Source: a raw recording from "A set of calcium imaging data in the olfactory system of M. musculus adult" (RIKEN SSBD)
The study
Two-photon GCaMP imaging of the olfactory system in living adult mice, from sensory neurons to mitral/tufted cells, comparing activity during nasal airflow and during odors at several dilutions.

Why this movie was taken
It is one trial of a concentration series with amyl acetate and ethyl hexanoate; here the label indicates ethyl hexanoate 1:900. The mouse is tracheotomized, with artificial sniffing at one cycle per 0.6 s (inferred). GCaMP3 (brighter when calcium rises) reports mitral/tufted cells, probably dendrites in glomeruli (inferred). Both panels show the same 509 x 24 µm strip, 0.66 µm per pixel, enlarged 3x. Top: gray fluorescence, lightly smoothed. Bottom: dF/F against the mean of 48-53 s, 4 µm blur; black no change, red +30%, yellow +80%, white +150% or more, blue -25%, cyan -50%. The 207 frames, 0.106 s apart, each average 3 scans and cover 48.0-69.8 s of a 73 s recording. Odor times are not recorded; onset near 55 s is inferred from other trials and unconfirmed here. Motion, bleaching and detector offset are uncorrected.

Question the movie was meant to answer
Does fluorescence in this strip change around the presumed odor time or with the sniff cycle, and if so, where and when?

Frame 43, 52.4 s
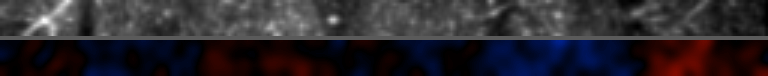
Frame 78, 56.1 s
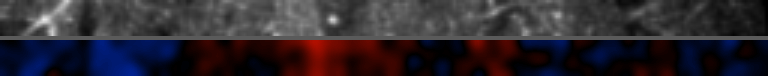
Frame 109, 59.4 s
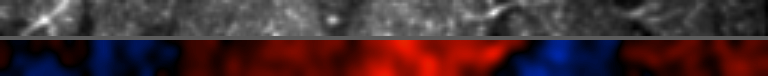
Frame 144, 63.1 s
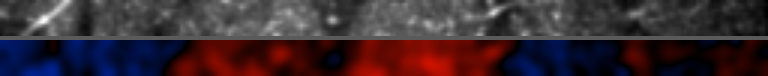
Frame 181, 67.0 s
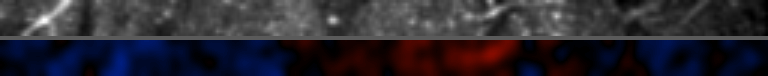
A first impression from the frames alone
Calcium builds sniff by sniff in one glomerulus-sized stretch, then fades well after presumed odor removal. The line kymograph shows discrete pulses about one sniff apart from 57.3 s, with peaks and troughs both climbing until about 62 s, then weakening to baseline by 64.9 s. It starts about 2 s after presumed onset and outlasts presumed offset by more than 3 s. Summation of incomplete decays alone should plateau within a few sniffs given GCaMP3 decay of a fraction of a second, so input or excitability probably grows too. Slow odor arrival and washout at this dilution is a simpler alternative.

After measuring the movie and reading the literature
Slow, late smell response that outlasts the odor
One patch of the mouse smell centre, probably one glomerulus, brightens about two seconds after the odor seems to arrive, climbs for several sniffs, jumps with its neighbours when the odor seems to stop, and fades about three seconds later; in the one trial with nine times more odor it started about two seconds later still, for a reason not tested.

What cannot be tested here comes first: no odor sensor, no image of the sensory input, no block of inhibition, and one trial per condition in one mouse. The time course is seen; its cause is not.

The glomerulus-sized stretch between the bright spot and the curved process already ripples at every 0.60 s artificial sniff before odor. When odor presumably arrives, the spot brightens at 55.2 s and the left process and next glomerulus dim by 55.3-55.6 s. This stretch does not rise. Its ripple shrinks below 47 of 47 overlapping pre-odor windows; then from about 57 s, in 8 of 8 neighbouring sub-columns, its level climbs at 0.089 per second, against at most 0.011 before odor. The first reader's observation is real, but what climbs is mostly a tonic level beneath an existing ripple.

At 61.2 s other stretches flash together and this one steps up with them. That is probably odor removal, since amyl acetate plateaus collapse at about that time. The stretch then halves at 64.0 s and is gone by 65.0 s.

Identical pulses summed from odor onset cannot do this: that model fails in 2 of 2 ethyl hexanoate trials (R2 0.50 and 0.29) yet fits 3 of 3 amyl acetate trials (0.94-0.98). A constant drive that starts late fits the odor period well (0.89 and 0.91), so delay is firmer than growth. A ramp does best over the whole response (0.92), though the off-jump may help it.

With nine times more ethyl hexanoate the stretch rose about two seconds later, with a flatter ripple, and jumped to about 0.70 after presumed removal. That speaks against slow arrival and for suppression competing with excitation. But the added delay is clear in only 2 of 5 regions, dilution is confounded with trial order, and shared recovery with suppressed neighbours appears in this trial (detrended r 0.59 and 0.61) and reverses at 1:100 (-0.37 and -0.27). I put waning suppression at 0.45, in the bulb or at the receptor. Growing glutamate input or slowly rising concentration remain open. For the tail I favour lingering odor: at 63.5-64.3 s, 5 of 7 regions stay raised at 1:100 against 3 of 7 here.

Averaging blurs times by about 0.3 s and cannot create the delay, but bulk signal can mix cells.

The nearest paper opened, PMC8059884, reports slow facilitating rises, slow returns and concentration-dependent recruitment in glutamate signals. Related: PMC4219419 (slow mitral responses) and PMC11908152 (less excitation at higher concentration). The likely source, Iwata and colleagues 2017, could not be opened. Left as new is one pair of trials in which the delay was longer with more odor. Randomised repeats with a nose sensor and input imaging would test it.

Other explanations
1. Slow odor arrival and washout. Arrival: against, same-trial responses at 55.2-55.6 s, and the nine-fold stronger trial starts later in this stretch. A slow rise in concentration after fast arrival is not excluded. Washout for the tail: for, at 63.5-64.3 s 5 of 7 regions are still above 2 SD at 1:100 against 3 of 7 here, and this stretch falls below 2 SD at 67.9 against 65.0 s; against, left process, G1 and G5 are below baseline by then in this trial. About 0.2 for the climb, 0.55 for the tail.
2. Slowly growing excitation (sensory-neuron or glutamate facilitation) without waning inhibition. For: published facilitating glutamate signals, and the detrended correlations at 1:100 that do not fit shared release. Against: does not by itself give the early loss of sniff ripple. About 0.25.
3. GCaMP3 summation with constant input from onset. Rejected in 2 of 2 trials, with 3 of 3 amyl acetate controls fitted. Constant input with a delayed start is not rejected for the odor period.
4. Movement, focus, laser or bleaching. Against: shifts up to 0.2 px, sharp borders, opposite sign in G4. Below 0.05.
5. Field-wide airflow or excitability change. Likely adds to the jump at 61.2 s, not to the local climb or tail.
6. Trial order or leftover odor instead of dilution, for the difference between the two ethyl hexanoate trials. Not testable here.

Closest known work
Nearest: PMC8059884 (opened), glutamate onto mitral/tufted dendrites. Same: slow facilitating rises, prolonged increases that return slowly after odor offset, suppression, concentration-dependent recruitment with a larger tonic component and less sniff coupling; calcium follows glutamate closely. Differs: glutamate as main signal, other mice, 2-4 s odor; in the passages read, higher concentration recruits slow rises, whereas in the one pair here it goes with a later rise. Left as new: only that later rise, in 1 pair of trials.
PMC4219419 (opened by passages): 15 s odors; mitral cells show slow rise and slow decay, persistent increase and occasional off-responses. Differs: cell bodies; sniff control not seen in the passages read.
PMC11908152 (opened by passages): glomeruli with non-monotonic concentration responses, modelled as needing interglomerular inhibition. Same: more odor can mean less excitation. Differs: awake, amplitude rather than delay.
PMC12236928 (opened by passages): cells of late or weak glomeruli are suppressed by earlier ones, within one sniff rather than across seconds.
PMC6597857 (opened by passages): artificial inhalation; mitral responses outlasting sensory input within single inhalations.
PMC7335155 (opened by passages): receptor-level antagonism with odor mixtures.
PMC6397952 and PMC4672005: not opened, abstracts only (concentration-change cells; adaptation).

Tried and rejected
Constant-drive summation from onset. Shared release from suppression as a general account: detrended correlation with the left process and G1 changes sign between the two trials. Motion and focus; the apparent 46-pixel shift in the amyl acetate 1:100 movie is read as a registration failure caused by its large response, not movement. Exponential fits for GCaMP3 decay were unreliable (offset pinned at its bound), so a range of decays was used. A single exponential on this stretch's tail failed (tau 13 s, meaningless). Baseline gray level differs between the odor series (0.20 against 0.11-0.14), so dF/F sizes are not compared across odors. Spearman 0.98 and 0.95 for the climbs are not used as significance tests, because sniffs are autocorrelated. dF/F sizes depend on an unknown offset.

